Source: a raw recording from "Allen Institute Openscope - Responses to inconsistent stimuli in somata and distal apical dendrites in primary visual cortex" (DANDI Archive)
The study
Mice on a running disc were habituated over days to consistent visual sequences; occasional inconsistent events were then introduced during two-photon imaging of layer 2/3 or layer 5 pyramidal cell bodies or distal apical dendrites. The collection was made to ask how these compartments respond to pattern-violating stimuli and how this changes with experience.

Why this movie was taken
One of 50 sessions from 13 mice, not chosen for its content. Awake female mouse 418779 (Rbp4-Cre_KL100;Camk2a-tTA;Ai93, 86 days), session 3 of 3; primary visual cortex, layer 5 cell-body plane, 375 µm deep. One panel: GCaMP6f, brighter when calcium rises with activity. Gabor images A, B, C, D then grey, 0.3 s each, repeat every 1.5 s (first A at 1.4 s); an inconsistent image replaces D at 15.8, 17.3, 18.8 and 20.3 s. The mouse is still for about 4 s, then runs, mostly at 30-38 cm/s; pupil diameter goes from 0.54 to about 0.7-0.8 mm. 160 frames, 0-47.58 s, each averaging 9 raw frames (about 0.3 s, as long as one image); 0.781 µm pixels; authors' motion correction, 0.8 px smoothing, fixed contrast. Single plane; may be rotated or mirrored.

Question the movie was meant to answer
Does fluorescence in this plane change over the clip, where and when, and is any change related to the images, the inconsistent images or running?

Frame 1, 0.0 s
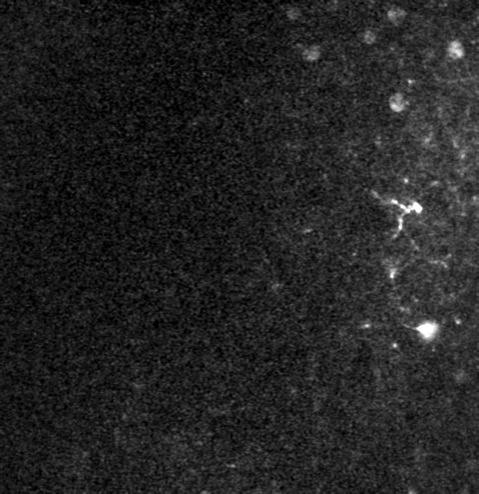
Layer 5 pyramidal neurons, the main output cells of visual cortex, are being watched here through GCaMP6f, which Rbp4-Cre and Camk2a-tTA restrict largely to this cell class. Spikes open voltage-gated calcium channels, calcium binds the sensor, and the soma brightens, then fades over several hundred milliseconds as calcium is cleared. In other work, these cells combine visual drive arriving near the soma with contextual input to their distal apical tufts, and locomotion and arousal change their responsiveness. The experiment will test whether a learned A-B-C-D sequence, a violated D, or running changes their activity.

At this moment the mouse is still and the first A has not appeared, so this is a baseline of grey-screen, low-arousal cortex. Most labelled somata are faint, consistent with low calcium. One soma with a tapering process is intensely bright, as is a beaded, branching process that probably belongs to a neuron lying mostly outside the plane. A single frame cannot say whether these are firing, hold high resting calcium, or simply carry more sensor; brief rises and falls would favour firing. Few cells show in much of the field, through sparse expression or poor optical access, so silence there cannot be inferred.

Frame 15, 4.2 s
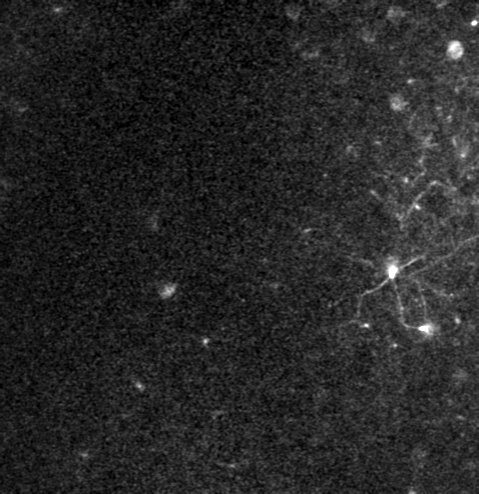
Individual layer 5 neurons are firing in brief, separate bursts, which answers the baseline question: much of the early brightness was calcium activity, not just extra sensor. The beaded arbor fades to a small bright spot by 0.6 s, flares again more weakly at 2.7 s and is nearly gone by 3.0 s, while the brightest soma declines but keeps a bright core. A soma nearer the lower edge peaks at 0.9 s, on a grey screen before any image, so some firing needs no stimulus. A small profile between the two bright centres brightens at 2.1 s, during C. At 2.7 s a trunk-like profile beside the brightest soma flares with two long branches and a short forked process, probably one neuron whose spikes invade its branches.

At 4.2 s another neuron lights up at its compact centre and along several thin dendrites, again probably by back-propagation. A cell in the apparently empty region also brightens between 3.6 and 4.2 s, so dimness there does not mean no neurons.

Both 2.7 and 4.2 s fall in the grey just after D, yet different cells are active, so no shared sequence response is evident yet. The 4.2 s events coincide with running onset, but one coincidence cannot establish a locomotion effect.

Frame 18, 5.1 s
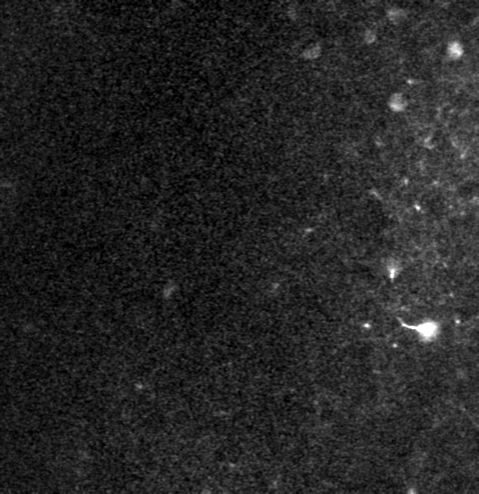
Two neighbouring layer 5 neurons now follow opposite courses as running begins, so the new running state is not driving this population uniformly. The neuron that filled its branches with calcium at 4.2 s is recovering: its dendrites dim by 4.5 s and are nearly lost by 4.8 s, while its centre shrinks to a small bright core. The thin branches probably clear calcium faster because they have more pumping membrane for their volume, though weak dendritic signal also sinks into background sooner. The cell in the dim region fades too.

The adjacent soma brightens at 4.5 s, dips at 4.8 s, then rises to its strongest level of this interval at 5.1 s, suggesting two bursts. Its tapering process rises and falls with it, so this segment probably belongs to that cell even though the other neuron's branch appears to meet it. The peaks fall near A and C, but a single cycle cannot separate image drive from running or spontaneous firing.

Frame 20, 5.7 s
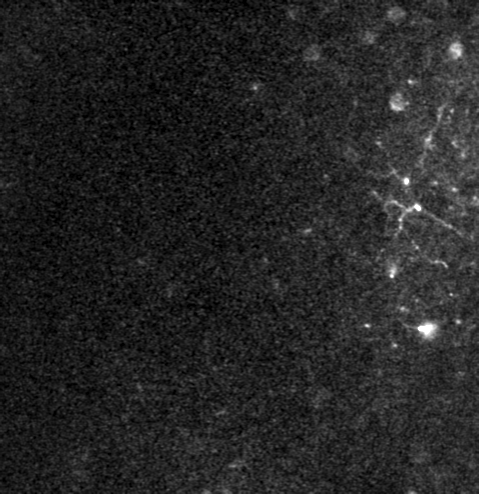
Calcium has spread through a branching dendritic arbor as the spatial focus of activity moves again. Near a persistent bright spot, branches begin to show at 5.4 s, and by 5.7 s they are sharp and extended; a second spot close by also brightens, with fine branches around it. These spots are probably apical trunks of deeper layer 5 neurons cut in cross-section, with oblique dendrites spreading from them. Spikes invading the trunk could explain the joint rise, and one cell or two could be involved. Running may shift the focal plane and alter which thin branches are visible, but the brightening of the trunk-like spots favours a real calcium rise.

The strongly active soma stays bright while its process dims quickly, consistent with recovery after 5.1 s.

The onset falls around D and the peak in the following grey, near the phase of the 2.7 and 4.2 s flares. That makes sequence timing worth testing, though spontaneous or running-related firing remains possible.

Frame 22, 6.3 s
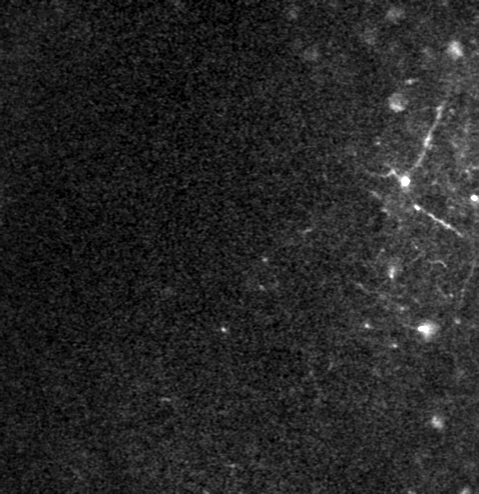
Calcium is now high in a second trunk-like neuron. Its compact centre, the long process running away from it and its short forked branches all strengthen between 5.7 and 6.0 s, and remain bright at 6.3 s. Such a joint rise fits spikes invading the whole local arbor, sustained through A and into B, so activity is not confined to the post-D grey phase I suggested testing.

Its neighbour behaves differently: the forked branches fade by 6.3 s while the straight process beside it brightens at 6.0 s and stays visible. That straight process follows the second trunk-like neuron's time course rather than its neighbour's, so it probably belongs to the second neuron, or to a cell driven with it. Somata and spots that were already in view hold their brightness and position as running starts, so a large shift of the plane is unlikely and calcium is the better explanation for these bright branches.

A trunk-like spot at the field edge and a soma near the lower edge also brighten progressively to 6.3 s, during B, while the persistently active soma declines slightly. Several cells are therefore active within two seconds of running onset, but one onset cannot separate running from image drive.

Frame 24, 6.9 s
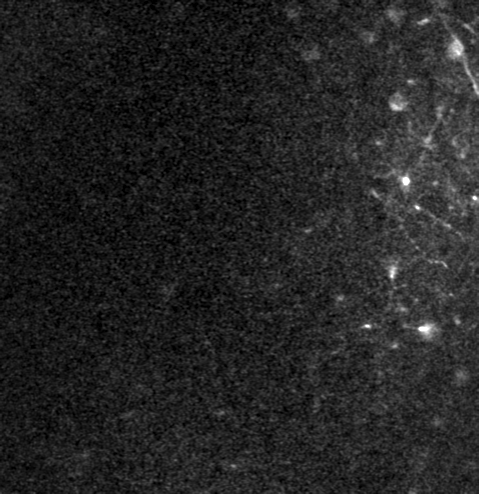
Calcium is clearing from the dendrites that were active at 6.3 s. The second trunk-like neuron's long process dims at 6.6 s and is only a faint, broken line by 6.9 s, with its forked branches nearly lost, while its compact centre stays bright. The straight process nearby fades over the same 0.6 s, which again ties it to this neuron. Both paths remain traceable as they dim, so falling calcium explains this better than a focal shift.

Activity meanwhile appears elsewhere. A process flanking an already moderately bright soma emerges at 6.6 s and strengthens by 6.9 s. Because the soma does not brighten in step, this may be another cell's dendrite passing close by. A long, thin dendrite also becomes traceable.

Near the lower edge, the soma that peaked at 6.3 s, during B, fades, while another peaks at 6.6 s, during C, then weakens. Each brightens without its neighbours changing, so brief firing fits better than tissue movement. This handover spans B, C and D, so no one image recruits the cells together; different cells could still prefer different images, which needs repeats.

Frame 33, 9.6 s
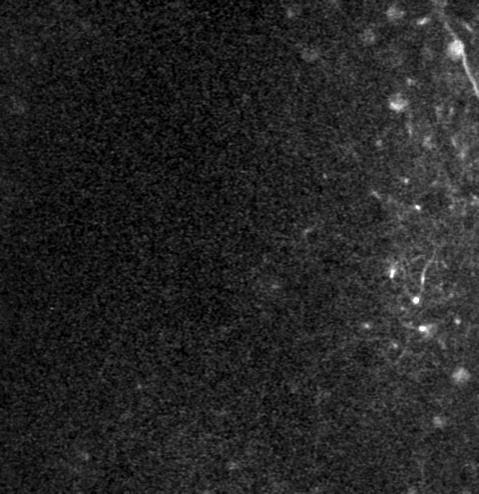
Repeats at a fixed place in the image cycle are beginning to appear, which suggests that the images drive some of these layer 5 neurons. At 7.2 s the trunk-like profile beside the persistently active soma flares with the same short forked process and long branches as at 2.7 s. Both flares fall in the grey just after D, three cycles apart, and the joint repeat suggests that these branches belong to one neuron. It is dim again by 7.8 s.

From 7.8 to 9.0 s little else fires, although the mouse keeps running, so locomotion is not holding these cells in sustained activity. The grey at 8.7 s passes without a comparable flare, so any drive is unreliable.

Two somata near the lower edge then repeat their earlier order: one brightens at 9.3 s, during B, as at 6.3 s, and the other at 9.6 s, during C, as at 6.6 s. An edge trunk also brightens again at 9.3 s. At 9.6 s the small profile between the two bright centres lights up strongly with a curved process; it had brightened at 2.1 s, also during C. The process flanking the upper soma returns too, now near C instead of D, while the soma hardly changes, again suggesting another cell's dendrite.

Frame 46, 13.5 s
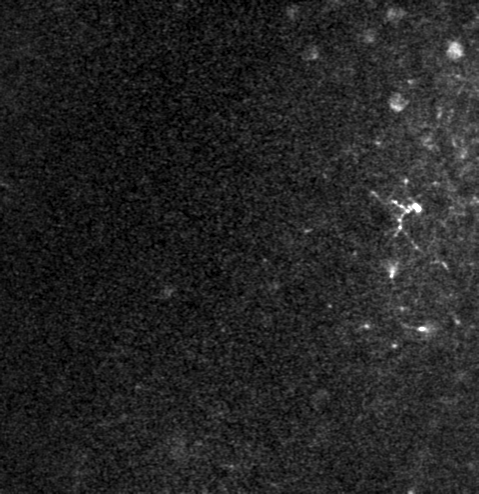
A layer 5 neuron fires hard at 13.2-13.5 s, loading a knobby, branching arbor with calcium. The arbor spreads from a bright spot, probably a trunk, that stayed modest through 12.9 s, and is the same one that flared at 0.0, 2.7 and 5.4-5.7 s. Its neighbours barely change, so a calcium rise fits better than a focal shift. Spikes invading the branches are the probable cause, though a local dendritic event is possible. The burst starts in the grey after D, close to the phase of its 2.7 and 5.7 s flares.

The small profile active at 9.6 s fades by 10.2 s and brightens again at 12.6 s, once more during C; the C between them, at 11.1 s, brought no response. At 11.1 s a cell at the lower edge flares instead, with fine branches on both sides, then clears over about a second. The process flanking the upper soma fades, then returns at 11.7 s, in grey, so unlike the small profile it keeps no fixed phase.

Firing during running is therefore sparse, but at least two cells favour particular moments of the expected sequence, before any violation.

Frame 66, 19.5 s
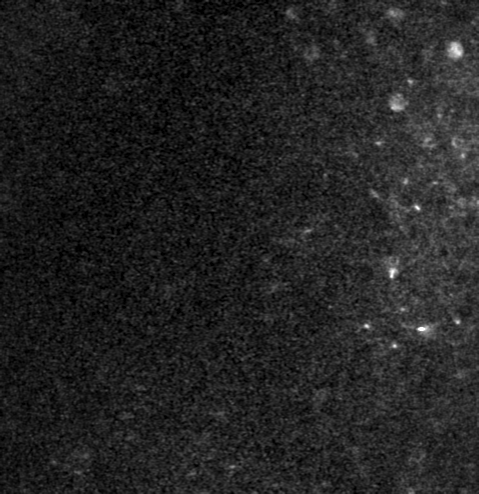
Layer 5 activity stays sparse as the first violations arrive, and the cells that respond mostly keep their earlier place in the sequence. The knobby arbor loses nearly all its branch signal by 14.4 s, leaving a small bright core, as expected after a brief burst. The small profile between the two bright centres flares during C at 14.1 s, weakly at 15.6 s and strongly at 17.1 s, with its curved process, and is silent at 18.6 s. The first violation at 15.8 s therefore does not stop its response to the next C. At 18.6 s a different small profile, farther from the bright cells, flares during C instead.

A soma in the dim region peaks at 14.4 s, during the expected D, and again at 15.9 s, during the first inconsistent image, so its second rise is not specific to the violation. The trunk-like profile beside the active soma flares at 16.2-16.5 s with its fork and long branches, starting just after that image ended. It fired at the same grey phase at 2.7 and 7.2 s without a violation.

Neither cell responds to the second or third violation, and the field is nearly silent by 19.5 s. A violation effect is not excluded, since only three have been tested, but these timings do not require one.

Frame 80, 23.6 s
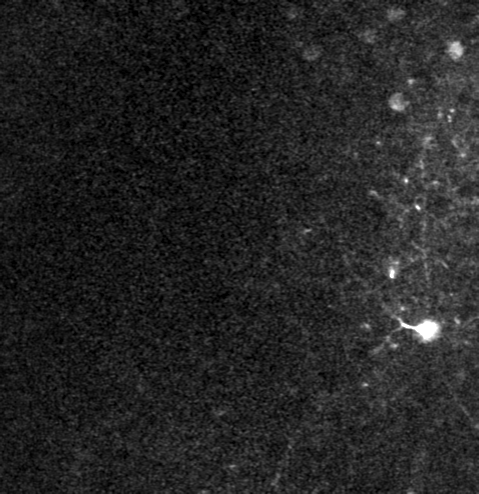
The persistently active layer 5 soma enters a strong firing episode. It stays modest through 22.7 s, then calcium fills the cell body and its process at 23.0 s, during C, and climbs further by 23.6 s, just after the expected D, when the forked dendrites also show. GCaMP6f rises within a few hundred milliseconds of a short burst, so continued growth over 0.6 s suggests a sustained spike train, probably invading the dendrites. The soma is saturated, so its true peak is hidden. Thin vertical branches farther away appear with it, but could belong to other cells.

The fourth violation runs from 20.3 to 20.6 s. In the very next frame, at 20.6 s, a neuron that had been quiet until now flares with a long straight process, and two other sets of dendrites light up; most are gone by 21.2 s. This is the best-timed candidate for a violation response, but the second and third violations were followed by little activity and the first by other cells, so no shared response is seen.

Image-timed firing continues: a lower soma brightens at 21.2 s, during B, as at 6.3, 9.3 and 16.8 s, and the small profile between the bright centres follows at 21.5 s, during C. At 23.0 s it is silent while the farther small profile flares.

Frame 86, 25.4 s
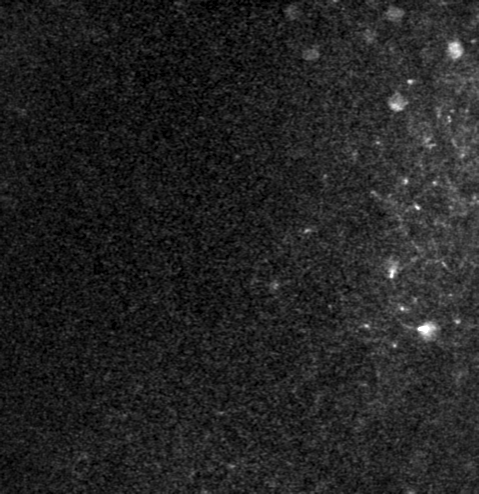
The strongly active layer 5 soma is recovering from its firing episode, and its dendrites lead the decline. The forked branches are nearly gone by 23.9 s and the main process is faint by 24.2 s, while the soma dims more gradually and still holds a bright core at 25.4 s. This fits the end of sustained firing followed by calcium clearance, fastest in thin branches.

Other neurons fire briefly meanwhile. The small profile between the two bright centres flares with its curved process at 24.5 s, during C, and has mostly faded by 24.8 s. It is the same cell that flared during C at 9.6, 14.1, 17.1 and 21.5 s, so image-timed firing now looks likely in this neuron, although it skips some cycles.

At 25.1 s, just after the expected D, a compact spot between the two bright cells flares with a process running past the active soma, and several distant dendrites become traceable; all fade by 25.4 s. The same spot brightened at 22.1 s, also in grey. The trunk-like profile that flared at 7.2 and 16.2 s stays dim here, so this is another neuron with a post-D preference. Its marked brightening favours calcium, though a brief focal shift could help reveal the thinnest processes.

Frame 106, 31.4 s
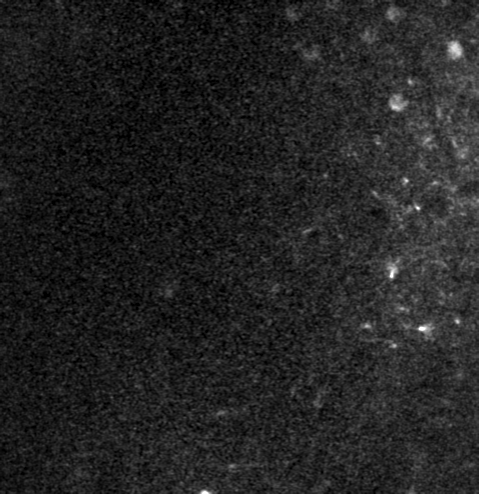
One small layer 5 profile between the two persistently bright centres is now firing repeatedly at one point in the image sequence. It brightens during C at 26.0 s, weakly, then strongly with its curved process at 27.5 and 30.5 s, and it never starts to flare at A, D or grey. It is the same cell seen during C at 24.5 s and in several earlier cycles. At 29.0 s it stays dark while the farther small profile flares, also during C. Two cells taking turns at the same image suggests that they prefer different versions of it; the patches' mean orientation varies between repeats, so orientation tuning is a likely reason, though the orientations are not visible here.

Other cells also keep their places. A lower soma and an edge trunk brighten at 27.2 s, during B, as at 6.3 and 9.3 s. The second trunk-like neuron, its long process and the straight process brighten together at 29.6 s, in grey, near the phase at which they started at 5.7 s. At 27.5 s long branched dendrites fill with calcium and are gone by 28.4 s, probably a brief burst.

A profile at the lower edge is bright at 28.4 and 31.4 s, near A onset, though movement across the edge could mimic this. The strongly active soma keeps clearing.

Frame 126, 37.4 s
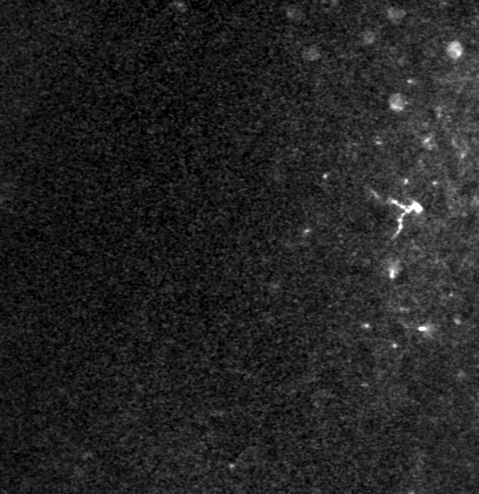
Several layer 5 neurons now fire in bursts that start in the grey after D, while the small profile stays tied to C. At 32.6 s the second trunk-like neuron brightens with its straight process, and beside it the knobby arbor starts to fill, peaking at 32.9 s. At 35.6 s the second trunk-like neuron fires again, together with a moderate burst in the star-shaped neuron that lit up at 4.2 s, whose branches show. At 37.1-37.4 s calcium loads the knobby arbor once more, the neuron seen at 0.0, 2.7 and 13.5 s. All three moments begin as D gives way to grey, so a delayed response to D, or to its removal, is plausible; each cell skips most cycles, and no violation occurs here.

The small profile between the bright centres flares with its curved process during C at 33.5 s and, with a weaker process, at 36.5 s, and only slightly at 32.0 s. At 35.0 s it is silent while the farther small profile flares. A lower soma brightens at 33.2 s, during B, just before the 33.5 s flare, as it did before the 27.5 s flare. Cells that respond in the same or opposite cycles fit shared or differing orientation preferences, although sequence position may also contribute. The lower-edge profile stays dark at 34.4 and 37.4 s, weakening that earlier hint.

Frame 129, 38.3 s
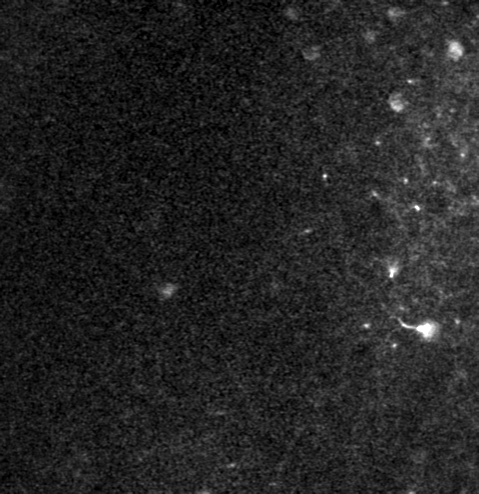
The persistently active layer 5 soma begins another strong firing episode as the burst in the knobby neuron ends. The knobby arbor active at 37.1-37.4 s loses nearly all its branch signal by 37.7 s while its core stays bright and then shrinks, again fitting spikes followed by fast clearance from thin branches. The soma is still modest at 37.7 s; calcium then rises in its cell body and curved process together by 38.0 s, during C, and the cell body fills further by 38.3 s, during D. This joint, growing rise suggests continued spiking. The similar episode at 23.0 s also began near C, but the many intervening cycles without one argue against reliable image drive.

A soma in the dim region also lights up at 38.3 s, during D, after barely showing at 38.0 s; its rises at 14.4 and 15.9 s also came during D. The small profile between the bright centres is only weakly visible at 38.0 s, during C, while the farther small profile flares, as at 23.0, 29.0 and 35.0 s. These two cells keep alternating at the same image. No violation occurs here.

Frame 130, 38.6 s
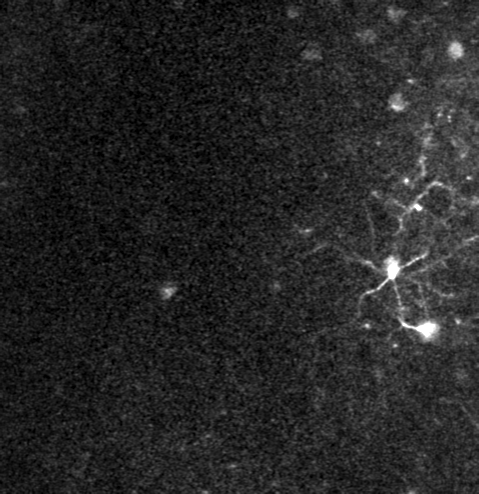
The neighbour of the strongly active layer 5 soma now fires too, and calcium fills its compact centre and many radiating dendrites in about 0.3 s. At 38.3 s only the centre showed; by 38.6 s it is saturated and branches extend on all sides, most likely invaded by back-propagating spikes. It is the neuron that lit up at 4.2 s and, more weakly, at 35.6 s, with the same branches. This star-like pattern suggests a soma with basal dendrites, though a trunk giving off obliques remains possible. One branch reaches the active soma's process, but contact in one plane does not show a synapse.

The knobby arbor also starts to brighten beside its spot, probably the 37.4 s neuron firing again. A long curved branch crosses the same place, but it showed with the star neuron at 4.2 s, when the knobby spot did not rise, and not with the knobby bursts at 13.5 and 37.4 s, so it probably belongs to the star neuron.

The active soma stays bright, so neighbouring bursts now overlap. This begins as D gives way to grey, the phase of the star neuron's earlier bursts, without a violation. Many such moments passed without one; local shared input, unreliable drive by D or chance could explain it.

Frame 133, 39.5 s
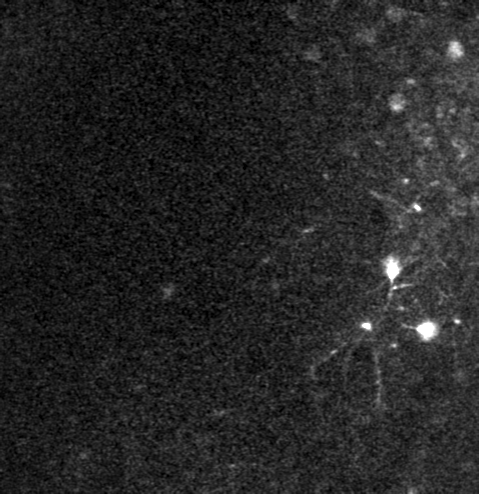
Calcium is now clearing from the dendrites of the overlapping burst, while the cell bodies stay loaded. The star-shaped neuron and the knobby arbor both peak at 38.9 s, near A onset. The knobby branches join a widened, saturated spot and have the same shape as at 37.4 s, which strengthens the case for that neuron firing again. By 39.2 s most branches have faded, yet both neighbouring somata remain saturated, as expected if larger volumes clear calcium more slowly. The soma in the dim region also declines.

At 39.5 s, during C, the trunk-like profile beside the active soma flares and fine dendrites appear, the cell from 2.7, 7.2 and 16.2 s. Those flares came in grey after D, so this one weakens a fixed post-D link. A short forked process between the two bright centres emerges with it. The same fork accompanied all three earlier flares of the trunk-like profile, so it belongs to that cell, or to one firing with it, even though it now appears to meet the star neuron. The small C-preferring profile stays dark in this cycle.

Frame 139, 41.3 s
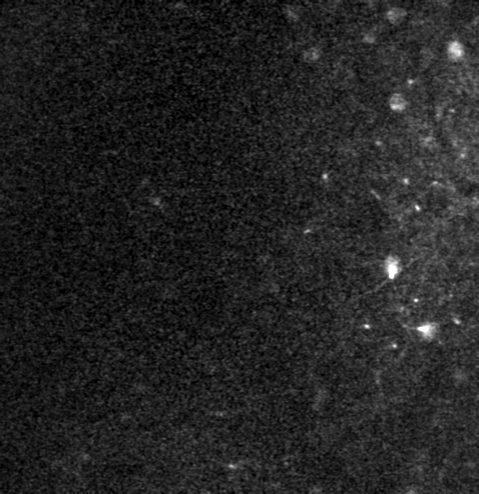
The overlapping burst is ending, and activity passes to other layer 5 neurons. The trunk-like profile beside the active soma and its dendrites, including the forked process, fade from 39.8 s, leaving a small spot by 40.1 s. The two large somata clear more slowly; by 41.3 s each has shrunk to a bright core.

At 40.1 s, as D gives way to grey, a cell near the lower edge brightens with fine processes on several sides, stays bright at 40.4 s and is a faint spot by 40.7 s, probably a brief spike burst. The second trunk-like neuron, its long process and the straight process light up at the same moment and are gone by 40.4 s. They did so together at 29.6, 32.6 and 35.6 s, each time in this grey phase, so a recurring response around the end of D is more likely than a focal shift.

At 40.7 s, during B, the lower soma that brightened at 27.2 and 33.2 s does so again, and at 41.0 s, during C, the small profile between the bright centres follows with a faint process. The same order appeared in those two cycles. By 41.3 s the farther small profile is also moderately bright.

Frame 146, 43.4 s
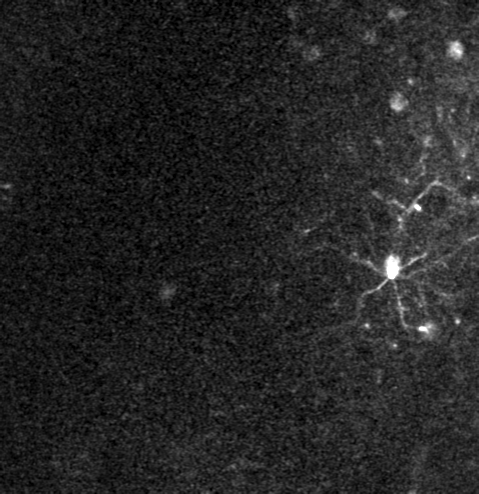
The star-shaped layer 5 neuron fires another strong burst, and calcium invades its dendrites over about 0.6 s. It holds only a modest core through 42.8 s; short branches appear by 43.1 s, and by 43.4 s the soma is saturated and branches extend on all sides, probably carrying back-propagating spikes. This growth suggests continued spiking. Its persistently active neighbour does not rise, so the two cells need not fire together as they did near 38.6 s. The knobby arbor nearby brightens in step, more weakly than at 38.9 s. It fired without the star neuron at 13.5, 32.9 and 37.4 s, so it is a separate neuron, and shared input is the likelier reason for brightening together here.

The star neuron's bursts at 4.2, 35.6, 38.6 and 43.1 s all emerge as D gives way to grey, but most cycles have none, so D can at best drive it unreliably.

At 42.5 s, during C, the small profile between the bright centres flares with a weak curved process, in the cycle after its 41.0 s flare. The farther small profile brightens too, the first clear cycle in which both respond. Their usual alternation is therefore a preference rather than strict exclusion.

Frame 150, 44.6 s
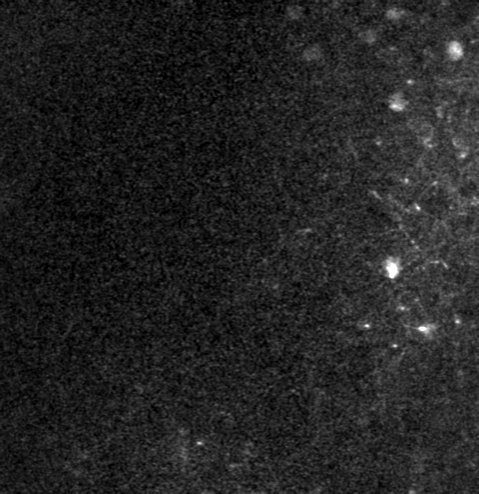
The star-shaped layer 5 neuron has stopped its strong burst, and calcium is leaving its dendrites much faster than its soma. Most branches dim sharply by 43.7 s and are nearly lost by 44.0 s, while the soma shrinks only slightly and still has a saturated core at 44.6 s. The knobby arbor fades on the same schedule; since it has fired alone before, this fits two neurons sharing input. A soma in the dim region also declines by 44.0 s, while the persistently active neighbour changes little.

The small profile between the bright centres flares at 44.0 s, during C, with a thin process beside it, then weakens and is gone by 44.6 s. It also fired at 41.0 and 42.5 s, so it has now responded in three consecutive cycles, after a long run of mostly alternate ones. A fixed 3 s rhythm is therefore ruled out, and drive that depends on something varying between repeats, such as orientation, fits better.

At 44.6 s, a thin beaded process and a hook-shaped one are faintly traceable together, as at 41.9 s. No nearby soma brightens with them, so a small focal shift is more likely than new firing.

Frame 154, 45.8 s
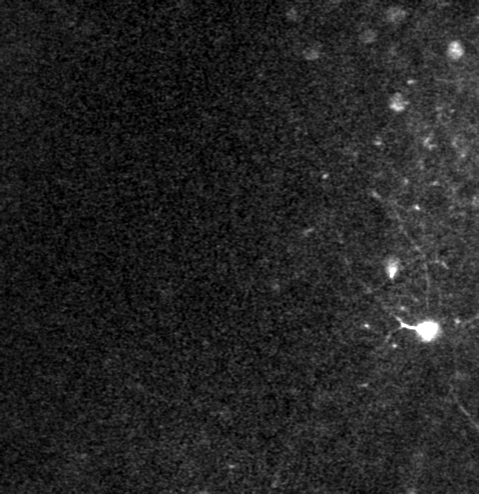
The persistently active layer 5 soma fires its third strong episode, while the star-shaped neighbour keeps clearing calcium down to a small core. Calcium rises in the soma and its forked process by 44.9 s, near A onset, eases slightly at 45.2 s, then climbs until the soma is saturated at 45.8 s, during D. This pattern suggests an initial burst followed by sustained spiking, although a small focal shift may explain part of the dip.

By 45.8 s, thin branches become traceable above, beside and below the soma, most likely its dendrites invaded by back-propagating spikes. One rises to meet the beaded process seen at 44.6 s, so that process may belong to this neuron.

The two earlier episodes began near C, but this one starts near A, weakening any link to a particular image. Image-timed firing goes on in other cells: at 45.5 s, during C, the small profile between the bright centres is silent after three responses in a row, and the farther small profile flares instead, as in most earlier cycles when the first one was silent at 18.6, 23.0, 29.0, 35.0 and 38.0 s. No violation occurs.

